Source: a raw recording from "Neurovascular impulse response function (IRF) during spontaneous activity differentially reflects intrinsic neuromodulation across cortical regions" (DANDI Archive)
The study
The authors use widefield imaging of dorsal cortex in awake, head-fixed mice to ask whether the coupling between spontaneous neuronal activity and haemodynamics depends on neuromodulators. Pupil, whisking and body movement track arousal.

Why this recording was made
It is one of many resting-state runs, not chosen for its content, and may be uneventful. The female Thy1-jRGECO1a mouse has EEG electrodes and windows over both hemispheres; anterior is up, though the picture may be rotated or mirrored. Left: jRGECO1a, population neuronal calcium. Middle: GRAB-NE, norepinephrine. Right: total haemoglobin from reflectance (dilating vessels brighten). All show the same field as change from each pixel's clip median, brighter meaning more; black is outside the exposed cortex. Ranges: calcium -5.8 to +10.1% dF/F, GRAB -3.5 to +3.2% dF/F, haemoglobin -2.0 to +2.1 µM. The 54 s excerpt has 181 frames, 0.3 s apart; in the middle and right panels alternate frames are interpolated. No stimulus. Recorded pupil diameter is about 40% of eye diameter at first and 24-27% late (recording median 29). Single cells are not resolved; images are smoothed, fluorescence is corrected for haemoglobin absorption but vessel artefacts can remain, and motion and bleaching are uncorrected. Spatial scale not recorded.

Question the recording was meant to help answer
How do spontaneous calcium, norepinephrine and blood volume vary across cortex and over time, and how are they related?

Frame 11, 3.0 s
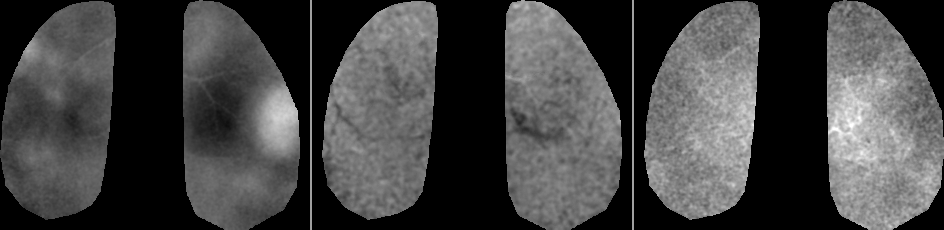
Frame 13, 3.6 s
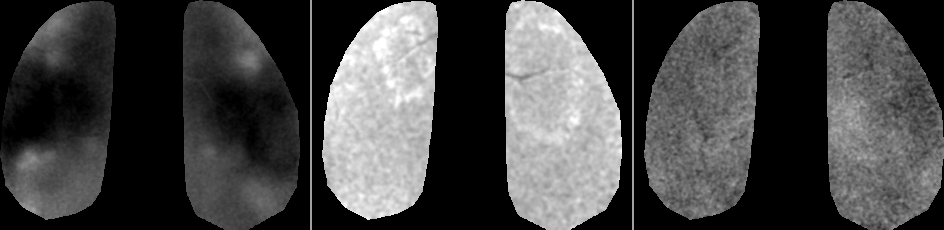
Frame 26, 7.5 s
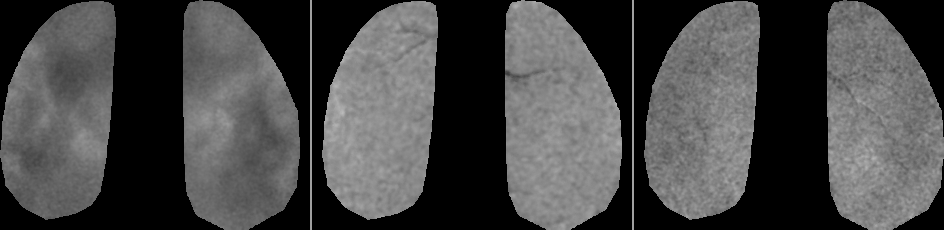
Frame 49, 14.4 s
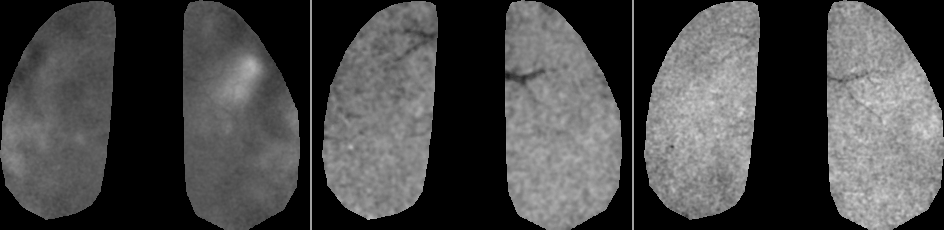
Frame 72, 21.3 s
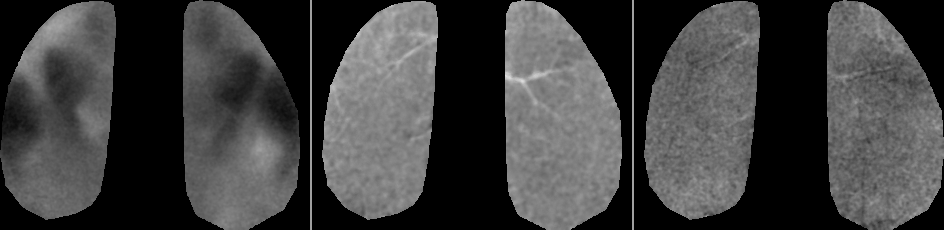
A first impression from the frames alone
The GRAB-NE rises have two separable spatial signatures, a ring mode and a vessel mode. Seen: at 3.6 and 30.6 s the paired anterior rings brighten strongly while the large vessels are faint or invisible. At 1.5, 15.3, 21.6, 52.2 and 54.0 s the vessels are bright with little or no ring. At 6.0, 9.0, 16.8 and 41.4 s both appear. The rings also go dark at about 27.6-32.4 s. A single contaminant scaled up and down should not change its pattern in this way. Inference: the ring mode may weight sensor-rich tissue and so carry more true sensor signal, while the vessel mode carries motion or residual absorption. If so, the opening 1.5 s 'norepinephrine pulse', which is mostly vessel mode, is the weaker candidate, and the ring-dominated rises at 3.6 and 30.6 s, both during deep calcium troughs, are the better ones. A spatially different absorption error at the rings remains possible.

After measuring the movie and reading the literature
Norepinephrine images hold separate ring and vessel patterns
In movies meant to show norepinephrine across the mouse cortex, ring-shaped patches and large vessels can brighten and dim in opposite directions, but the rings follow local blood volume so closely that they cannot be taken as the cleaner norepinephrine signal.

The first reader saw two spatial patterns in the GRAB-NE panel, and both are there. With a ring mask taken from the mouse's other run, the rings are bright while the large vessels are black at 4.2 s, and dark while the vessels are bright at 15.0 and 51.6 s. The two excesses have opposite sign in 14 of 34 strong samples and correlate at 0.11. One contaminant of fixed pattern cannot do this. Ring patches of raised gain occur in 5 of 5 other movies, but clear separation from vessels in only 3 of 5; in mouse 332 they mostly move together.

The reader's further step, that the ring is the better norepinephrine signal, could not be tested directly: there is no expression map, raw fluorescence or full-rate data. The tests that could be run do not favour it. In 5 of 5 GRAB-NE clips, from three mice, ring excess falls as local blood volume rises, with nearby GRAB removed (partial r -0.80 to -0.91); same-shaped masks elsewhere almost never match this. Norepinephrine constricts vessels, so the sign alone is ambiguous. But the relation peaks at zero lag; blood leads in 3 of 5 clips, the other two are symmetric, and in none does blood follow. In this mouse whole-field GRAB has no memory over 0.6 s, too fast for the sensor by general knowledge, and the rings amplify fast change at least as much as slow.

Several results go the other way. Part of the ring gain survives removal of blood volume. Ring excess ignores pupil in 3 of 5 GRAB clips but follows it in two. The mutant-sensor mouse has a patch of similar gain (1.41), but with positive blood relation, hardly beyond displaced masks, and it too follows pupil. One mutant animal therefore shows only that such a patch can exist without a working sensor.

I infer, without direct evidence, that the patches are expression or injection sites where light travels differently and a haemoglobin correction fits badly; their varied shape and one-sidedness in mouse 332 agree. The vessel pattern partly follows vessel blood volume (r -0.57), with two thirds unexplained. Frame thinning may have aliased pulsation into the fast part; median subtraction and smoothing cannot draw a ring.

Blood-driven GRAB-NE signals are already published (PMC12119086). What remains is a caution: the rises at 3.6 and 30.6 s should not be ranked above the opening one on pattern alone. The source paper could not be read.

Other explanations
A. Ring excess is mainly true NE from sensor-rich tissue, about 15-20%. For: remaining gain; pupil relation in 2 of 5 GRAB clips. Against: no pupil relation in 3 of 5 (detrended -0.05, 0.20, -0.00); HbT lock at zero lag; fast gain. Pupil is not decisive, since the mutant's ring excess also follows it (detrended 0.75).
B. One contaminant of fixed pattern: rejected for this mouse by opposite-sign frames; not rejected for mouse 332, where the modes mostly covary.
C. Motion: 2 s mean |rx| and |vx| do not significantly follow the accelerometer in either 335 run (Spearman p 0.06-0.69), but bins are too coarse for breathing or pulse. It may explain much of the vessel mode: nearby GRAB and vessel HbT explain only 33% of vx.
D. Aliased pulse or breathing: plausible for the fast part; not testable at 0.6 s.
E. A fixed anatomical NE ring: unlikely; shape differs among mice and it is one-sided in 332.
F. Made by processing of the excerpt: median subtraction, smoothing and contrast act alike on ring and surround and cannot draw a ring. Keeping every 6th frame could alias fast pulsation into the time courses and create the lack of memory; interpolation misleads on even frames. The authors' haemoglobin correction could produce the ring residual itself.

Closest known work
PMC12119086 (opened), the nearest: widefield GRAB-NE1m responses resembled those of GFP, and haemodynamic occlusion varies across cortex and depth. Same: GRAB change shaped by local blood absorption. Differs: no ring patches, no separate patch and vessel modes, no maps after haemoglobin correction.
PMC11177117 (opened): a similar jRGECO1a/GRAB system; haemoglobin conversion uses factors constant in space, with path lengths from simulation. Same: a correction that could leave local error. Differs: reports no ring residual; sensor given by neonatal sinus AAV.
PMC10272411 (opened): GRAB-NE decay 14.5 s after an NE puff in slices, which includes clearance, so not a sensor off-rate.
PMC7647397 (abstract only): depth and spread of widefield fluorescence; a lead.
Left as new: only the description of patch-shaped residuals separable from vessels in this dataset.

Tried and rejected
PCA gives no clean ring component: PC1 (78%) whole field with ring emphasis, PC2 (7%) large vessels, PC4 (2%) includes rings. Ring in calcium: weak (gain 1.10, r 0.98). 'HbT always precedes ring excess': narrowed to 3 of 5 clips. Mutant mouse as proof that rings need no NE: too weak, because its HbT relation has the other sign, HbT itself has raised ring gain (1.18) and displaced masks nearly match it. Pupil as arbiter: rejected. Masks for 306 and the mutant came from the first half and were tested on the second; a check used the same clip for both.

